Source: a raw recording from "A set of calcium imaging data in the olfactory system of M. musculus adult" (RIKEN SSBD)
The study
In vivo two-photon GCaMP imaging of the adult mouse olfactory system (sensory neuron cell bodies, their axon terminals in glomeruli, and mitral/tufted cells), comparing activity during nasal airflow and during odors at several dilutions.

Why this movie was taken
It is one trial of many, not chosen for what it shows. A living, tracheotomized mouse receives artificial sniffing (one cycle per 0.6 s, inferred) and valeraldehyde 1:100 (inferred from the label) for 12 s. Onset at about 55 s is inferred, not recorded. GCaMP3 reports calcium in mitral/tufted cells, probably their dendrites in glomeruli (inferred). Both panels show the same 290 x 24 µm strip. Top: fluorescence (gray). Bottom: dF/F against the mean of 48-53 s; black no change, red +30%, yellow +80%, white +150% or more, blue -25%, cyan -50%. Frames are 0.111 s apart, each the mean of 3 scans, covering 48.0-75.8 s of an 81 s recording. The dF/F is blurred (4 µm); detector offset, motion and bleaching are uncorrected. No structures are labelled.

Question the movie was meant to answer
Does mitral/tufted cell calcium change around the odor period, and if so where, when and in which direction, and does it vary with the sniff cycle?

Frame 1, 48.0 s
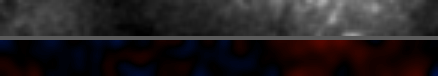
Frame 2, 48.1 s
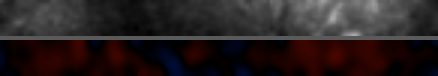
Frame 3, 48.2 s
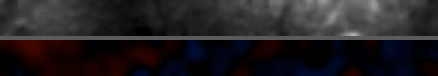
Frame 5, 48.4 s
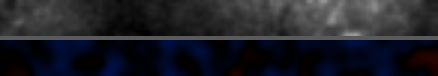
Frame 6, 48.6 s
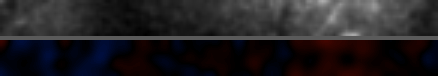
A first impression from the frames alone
The sniff-phase lag between two regions is long with airflow, nearly vanishes during odor, and returns. Cycle averages in the notes give a far-end lag of about 0.14-0.15 s before odor, about 0.04-0.05 s during odor and about 0.2 s afterwards. Frames show the opposition directly in airflow (53.1 s and 54.3 s: far end high, bright region low) and joint peaks or troughs during odor (65.4 s, 66.9 s). A fixed conduction or scan delay cannot change like this. Inference: mechanical and odor drive may reach receptors at different sniff phases in different glomeruli, or odor-recruited inhibition may synchronize glomeruli. Odor saturation could also shift peaks earlier through waveform shape alone.

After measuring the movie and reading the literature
Odor nearly aligns two out-of-step brain patches
Two patches of one mouse's smell centre pulse with each artificial sniff; in plain air one runs almost a third of a cycle behind the other, during a strong odor the gap shrinks to about 7% of a cycle, and within a few seconds after the odor it opens up again, in all four repeat trials at this one site.

What cannot be tested here comes first: without a sniff trace, cell labels, receptor-input imaging or an inhibition block, the cause of the timing change is inferred. What is seen is the timing itself, in one pair of regions at one site, over four repeat trials.

In the olfactory bulb, plain airflow makes output-cell calcium pulse once per sniff. This strip holds at least two responsive territories, a dim one at the left and a bright, fibrous one at the right. Both pulse at about 1.67 Hz before, during and after odor.

The first reader's claim holds. The left territory peaks 164-212 ms after the right in air, 34-42 ms after it in valeraldehyde, and 171-227 ms after it once odor ends. Cut into 1.2 s windows, 20 of 20 airflow windows show a long lag, 36 of 36 odor windows a short one, and 18 of 20 later windows a long one. "Nearly vanishes" should read "shrinks to about 7% of a cycle". The return rests on a normal left signal against a right signal reduced about threefold. The right-edge patch does not behave this way.

Most of the change is the left territory moving earlier, by 180-220 ms, against 54-65 ms on the right. Low amplitude does not mimic it, and simulated sensor nonlinearity shifts phase by at most 13 ms. Averaging and smoothing treat both regions and all epochs alike. Movement is the most serious artefact: the left side also carries a 2.6-2.7 Hz component, probably breathing, and removing estimated shifts cuts its airflow amplitude by 18-29%. The lag itself survives that removal, at 151-218 and 148-222 ms. Movement is unlikely, not excluded.

The simplest account is that each territory has its own phase under airflow, and a four- to six-fold larger odor drive arrives at nearly the same phase in both. Removing the airflow component leaves 35-58 ms, so the small remaining lag belongs to the odor drive. The reader's idea that odor-recruited inhibition synchronizes glomeruli is neither shown nor needed.

The kind of result is known. Late putative mitral cells advance with odor while tufted cells stay fixed (PMC7378796). The probable source, Iwata et al. 2017, is described by others as reporting glomerulus-specific airflow phases and odor-caused shifts (PMC12506969), but could not be opened.

One less expected detail: the left leads on the first odor sniff in 4 of 4 trials, then follows in 73 of 73 later sniffs. Slow frames and an unrecorded valve make this a lead, not a finding.

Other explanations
1. Mitral/tufted mixture or inhibition gating, a variant counted inside the 70% (about 30-35%): L's airflow signal dominated by late, inhibited mitral cells that advance when odor excites them. For: same direction and similar size as published cell-type data. Against: both territories should contain both cell types. Not testable here.

2. L's airflow signal is a suppression in time with R's excitation. About 15%. Exact antiphase would be 300 ms; measured 164-227 ms, and L starts to fall before R rises. Inhibition from unseen glomeruli remains possible.

3. Sniff-locked movement or depth change makes L's airflow phase. About 10%. For: L carries a separate 2.6-2.7 Hz component, 0.019-0.028, probably breathing; apparent R shifts at 1.67 Hz reach 0.3-0.45 px; motion regression lowers L amplitude. Against: lag survives that regression at 151-218 and 148-222 ms; gain term about 5 SE or more in L before odor in every trial. In-plane regression cannot remove all depth movement.

4. Sensor saturation or waveform shape. Under 3%: simulated nonlinearities shift the fundamental by at most 13 ms against about 140 ms needed; 0.05% of pixels saturated.

5. Noise at low amplitude. Under 1%.

6. Projection, averaging or excerpting. Under 1% for the change. Three-scan averaging, smoothing and display gamma act alike on both regions and all epochs; no duplicate frames. A scan delay is constant, and rows differ by under 40 ms. It could bias the absolute 40 ms by a few tens of ms if the slow axis ran along the strip; scan direction is not recorded. The excerpt starts 7 s before odor and stops 8.6 s after offset, so slower recovery is unseen.

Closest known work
Nearest opened: PMC7378796. In anesthetized mice putative mitral cells fire late in plain air and advance with odor (268.6 to 206.7 ms), while putative tufted cells stay put (150 vs 160 ms, odor and baseline not significantly different). Same: the late population advances, so the gap shrinks from about 110-120 to about 47-57 ms (my subtraction). Differs: cell types rather than two imaged territories, natural breathing, no recovery and no onset-order test in the parts read. Left as new: the same convergence between two simultaneously imaged territories under fixed artificial sniffing, with return after odor, at one site.

PMC12506969 (opened): secondary account of Iwata 2017; glomerulus-specific airflow phase and odor-caused phase shifts. Probably the same dataset; no pairwise lag in the passages read.

PMC6597857 (opened): artificial-inhalation imaging of mitral and tufted cells; clean-air responses too rare to compare latencies.

PMC5179112 (opened): respiration gates when sensory input drives mitral/tufted cells; light stimulation, not odor against airflow in two glomeruli.

PMC3027679 (opened): airflow alone synchronizes some rat mitral/tufted cells; no glomerular pair phase in the passages read.

PMC13116878 (opened): stable glomerulus-specific basal activity, partly airflow-evoked; sniff phase not addressed in the passages read.

PMC6397951 (title and opening only): glomerulus-specific onset latencies in juxtaglomerular cells.

Iwata et al. 2017 Neuron: not available, not opened.

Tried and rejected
Right edge as the far end: lag does not shrink and is unmeasurable after odor. Leftover airflow vector as cause of the residual 40 ms: subtraction leaves 35-58 ms; shared-phase prediction is -1 to -19 ms. Saturation or waveform shift: at most 13 ms in simulation. Noise: shrunken odor traces never exceed 93 ms. Motion: regression keeps the lag but lowers L amplitude. Frequency misfit: best-fit frequency 1.6672-1.6685 Hz across trials. Patch registration during odor was confounded by real activity gradients, so only airflow values were used. Off-frequency phase consistency was not a clean null with four trials: 2.0 Hz gave 0.78-0.87 and pre-odor 2.62 Hz 1.00, so cross-amplitude was used too: 20-fold above the next frequency tested before odor and about 11-fold after.

